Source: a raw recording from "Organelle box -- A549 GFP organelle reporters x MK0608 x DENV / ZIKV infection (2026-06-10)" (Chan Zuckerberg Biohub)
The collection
Live A549 human lung adenocarcinoma cells carrying a GFP organelle marker and an mCherry virus reporter were imaged with or without dengue or Zika virus, and with MK-0608 (a chemical inhibitor of viral genome replication) or its solvent DMSO. The wells allow organelles and reporter to be compared across infection and drug.

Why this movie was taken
It is one field of the uninfected, drug-treated control (MK-0608, 30 µM); no virus was added. Top left: GFP-G3BP1, a marker for stress granules. Top right: label-free phase, one plane. Bottom left: mCherry pAL40, a dengue infection sensor; from general knowledge, such sensors are anchored in the endoplasmic reticulum and move into the nucleus when cut by the viral protease. Bottom right: merge, GFP green, mCherry magenta. Spinning-disk confocal; 0.352 µm per pixel. Only 3 frames, at 0, 6 and 12 h after the first; later out-of-focus frames were cut. GFP is a maximum projection that may not span the whole cell depth. Display uses gamma 0.7 and fixed contrast; the brightest parts can saturate. Bleaching, drift and focus are uncorrected, and cells can move, divide or detach unseen between frames.

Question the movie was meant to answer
In uninfected cells given MK-0608, how are G3BP1 and the sensor distributed, and does either, or the cells' appearance, change over 12 h?

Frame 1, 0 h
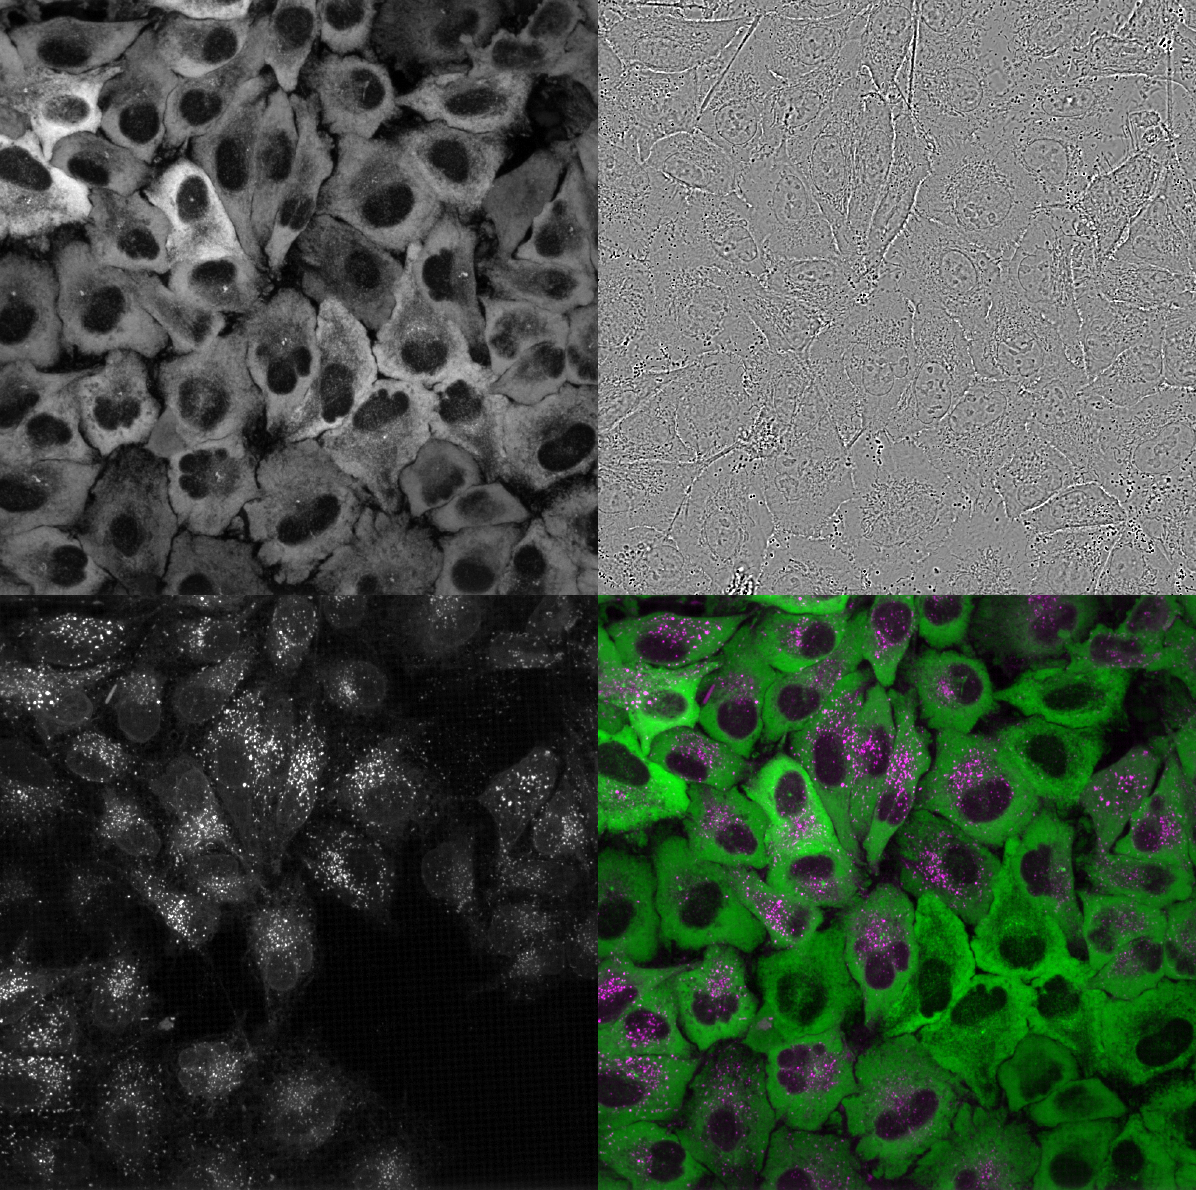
These A549 lung carcinoma cells form a nearly confluent epithelial sheet carrying two reporters that should stay quiet without virus. G3BP1 is an RNA-binding protein that is normally dispersed in the cytosol. In other work, when stress kinases such as PKR stall translation, it condenses with released mRNA into stress granules. The sensor should remain on ER membranes until dengue protease cuts it, freeing mCherry to enter the nucleus; a published reporter works this way (PMC9640912). MK-0608, a nucleoside analogue aimed at the viral polymerase, has no viral target here, so the experiment asks whether drug and imaging alone disturb either reporter or the cells.

The cells are now largely unstressed by this measure: G3BP1 fills the cytoplasm and is mostly excluded from nuclei, with expression differing between neighbours. Many cells hold one or a few small G3BP1 specks beside the nucleus, perhaps minor granules or aggregates; uninfected cells in DMSO have them too, and no cell shows abundant large granules. One angular cell beside a gap has no nuclear void; it may be thick or entering mitosis. Sensor expression is patchy, and many cells lack detectable signal. Expressing cells show a faint haze and many bright perinuclear puncta, probably mCherry accumulating in lysosomes or as aggregates, while their nuclei are not brightly filled, so there is no clear sign of cleavage. Several cells have lobed nuclei, which may reflect earlier faulty divisions; this field alone cannot tie them to the drug.

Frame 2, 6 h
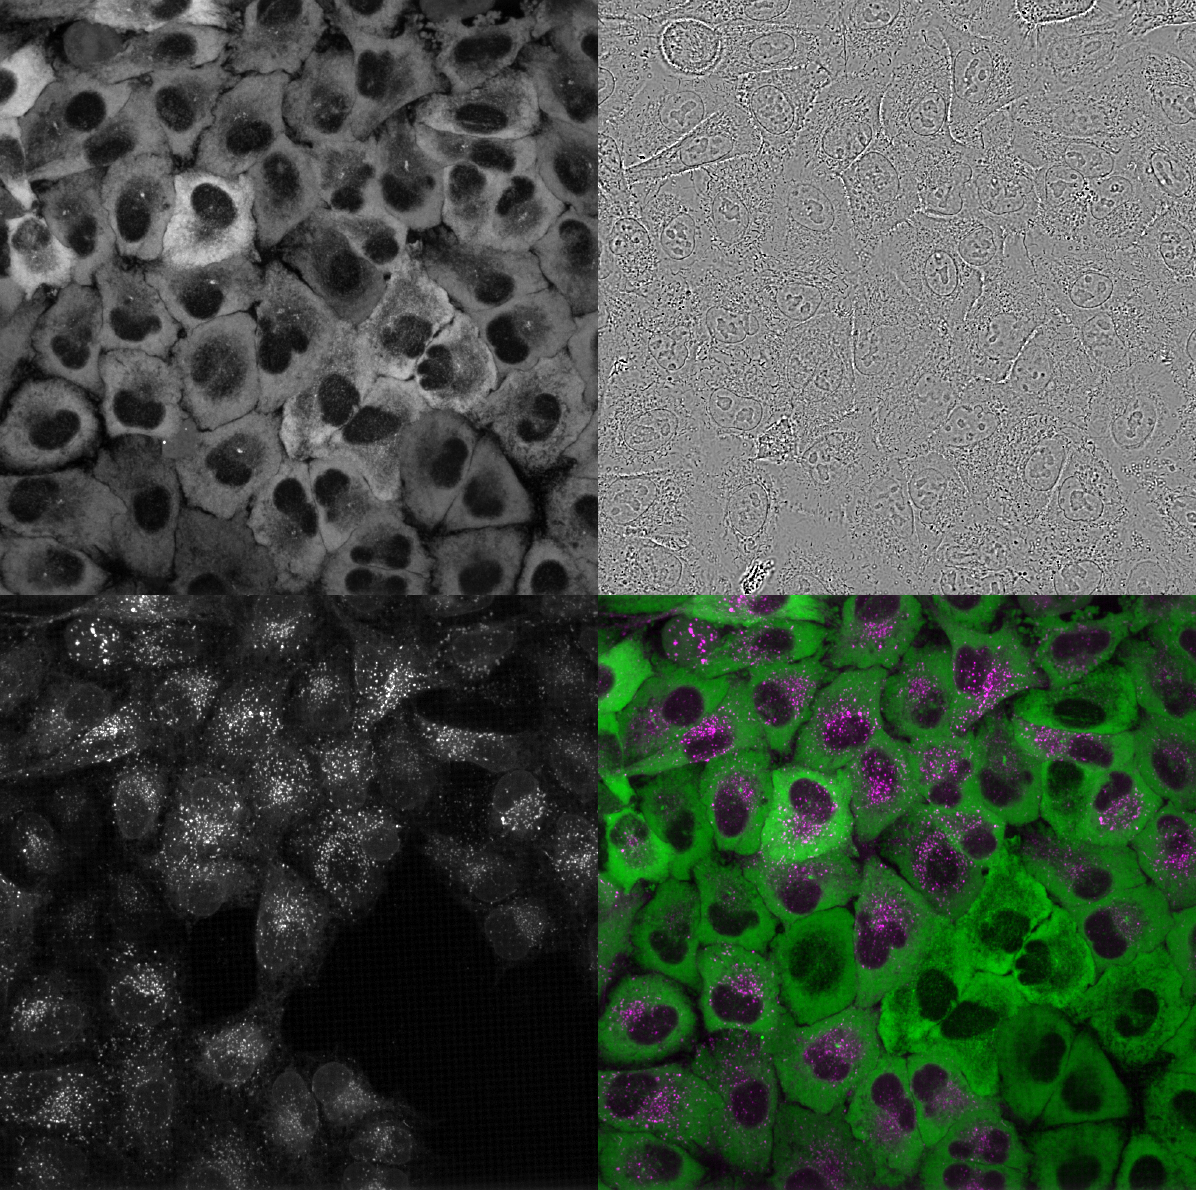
Over these 6 h the sheet remodels without either reporter signalling stress or cleavage. Cells shift and spread, closing most of the gaps toward one side, and several spindly neighbours are replaced by broader, polygonal cells, probably the same ones flattening as they migrate. G3BP1 stays dispersed and excluded from interphase nuclei, with only isolated specks, so widespread stress-granule assembly is not evident at this time point; a transient response between frames would be missed.

The sensor remains in perinuclear puncta. Some nuclei carry a faint haze, as at the start, but none has clearly filled with mCherry, as expected without viral protease. Sensor-negative cells still form one main patch, consistent with related cells sharing low expression, though at least one isolated negative cell lies outside it.

One cell has rounded up, with G3BP1 lacking a nuclear void and coarse mCherry clumps; it may be in mitosis or detaching. A second void-less, thick-edged cell is cut by the edge of the field. Two adjacent sensor-positive cells near a formerly single cell could be daughters. At least one lobed nucleus persists, so it is not a passing deformation.

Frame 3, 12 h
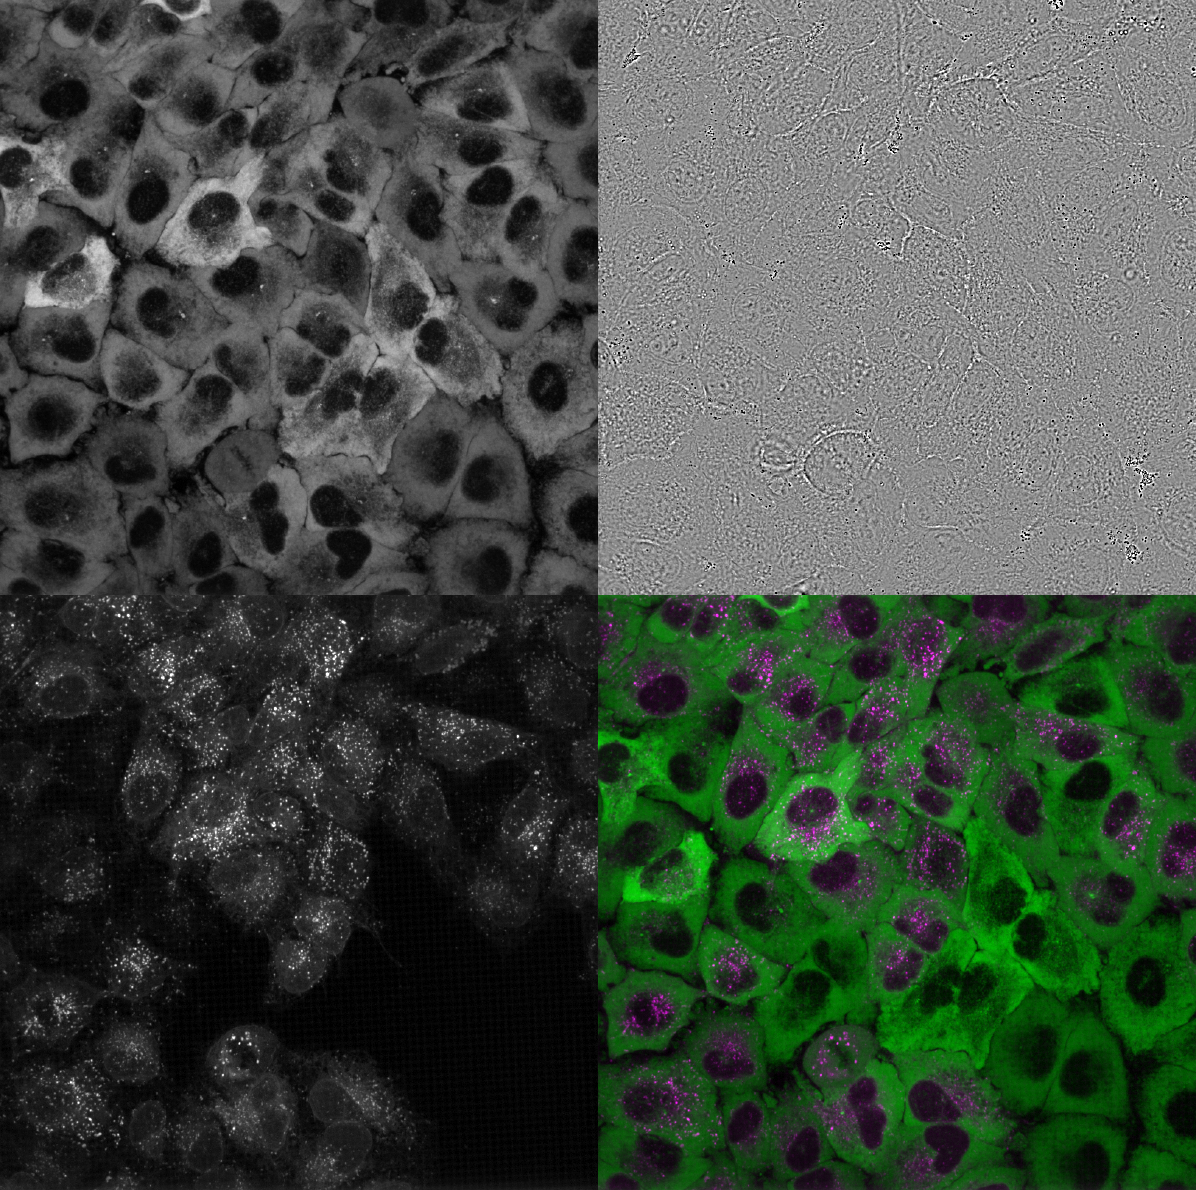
At least one cell is in mitosis after a further 6 h in drug. One rounded cell at the edge of the sensor-negative patch has lost its nuclear void, and G3BP1 fills it except for a thin central bar about 12 µm long. This is what a metaphase plate looks like once the nuclear envelope breaks down and packed chromosomes exclude the protein. A cell with a lobed nucleus held this place at 0 and 6 h; if it is the same cell, lobing does not bar entry into mitosis. Its mCherry bodies sit in coarse clumps around a clear centre, which makes mitosis likelier for the similar rounded cell at 6 h. Two small, abutting cells now lie near that cell's former place and may be its daughters. Another void-less cell has only a soft central dip in G3BP1 and fine puncta, so it may simply be thick. Close pairs among the sensor-negative cells were already neighbours at 6 h and do not record new divisions.

G3BP1 otherwise remains diffuse with isolated specks, and the sensor stays in puncta and faint nuclear rims, fitting ER retention plus probable lysosomal accumulation. Neither reporter shows stress-granule assembly or clear cleavage at the sampled times. Lobed nuclei persist, but uninfected cells in DMSO have them about as often, so they need no drug explanation. Subtle drug effects remain open; changed phase focus limits judgement of cell texture.

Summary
These A549 cells carry two reporters for virus-triggered events. G3BP1 stays dispersed until translation stalls, then can condense with mRNA into stress granules. The sensor is thought to sit on ER membranes until dengue protease frees mCherry to enter the nucleus. MK-0608 targets the viral polymerase, which is absent here, so both reporters should stay quiet.

At 0 h the sheet is nearly confluent, G3BP1 fills the cytoplasm, and the sensor lies in a faint haze and bright perinuclear puncta, probably lysosomes or aggregates. By 6 h cells have shifted, broadened and closed most gaps, and one has rounded up. At 12 h a rounded cell shows G3BP1 excluded from a thin central bar, most likely a metaphase plate, so at least one cell appears to have entered mitosis in drug. Lobed nuclei and a sensor-negative patch are present in all three frames. Neither reporter changes compartment in interphase cells.

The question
Largely answered at the sampled times. At 0, 6 and 12 h, G3BP1 is diffuse in the cytoplasm and largely excluded from interphase nuclei, with only isolated specks, so no widespread stress-granule response is evident. The sensor remains in puncta, haze and faint nuclear rims, and its typical nuclear level stays about equal to that just outside (ratio near 1.0). Both reporters can respond in this collection: in a dengue-infected DMSO field the ratio rises from about 0.9 to 16 over 18 h, and some cells there form many G3BP1 granules. Here the puncta look finer and dimmer by 12 h and overall G3BP1 signal falls by about 14%; similar declines in two uninfected DMSO fields of another well make bleaching or focus likelier than the drug. Cells become more tightly packed, from roughly 55 to 69 by eye, through division, cells entering the field or both. Six-hour gaps could hide transient granules or cell loss. With one well per condition compared, subtle drug effects cannot be excluded.

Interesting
1. Many nuclei are lobed or kidney-shaped from 0 h, and in some the sensor puncta and a G3BP1 speck gather beside the indentation. Uninfected DMSO fields show lobing about as often, so the drug is an unlikely cause. The centrosome and its clustered organelles may indent the nucleus, or earlier divisions may have failed. In other A549 work, TGFβ-induced nuclear deformation needed vimentin (PMC11647624). Vimentin, lamin and centrosome staining with DNA content would test this. The metaphase cell at 12 h probably had a lobed nucleus earlier; following its daughters would show whether lobing is inherited or remade.

2. The rounded cell at 6 h and the metaphase cell at 12 h hold coarser mCherry bodies than average for their frames, though not clearly fewer. Mitosis may cluster or fuse these compartments, though rounding alone could stack them in the image. Confidence is low. Imaging LAMP1 and DNA in three dimensions every few minutes would help.

3. Sensor-negative cells form a contiguous patch throughout, although they express G3BP1. Similar dark patches occur in fields of other wells, so the drug is not needed to make them. Related cells may have silenced or never received the sensor gene. Persistence of the patch is clear; shared ancestry is a guess. Lineage tracking, cell sorting and measurement of transgene copies and mRNA would separate these possibilities. Such cells could not report infection.

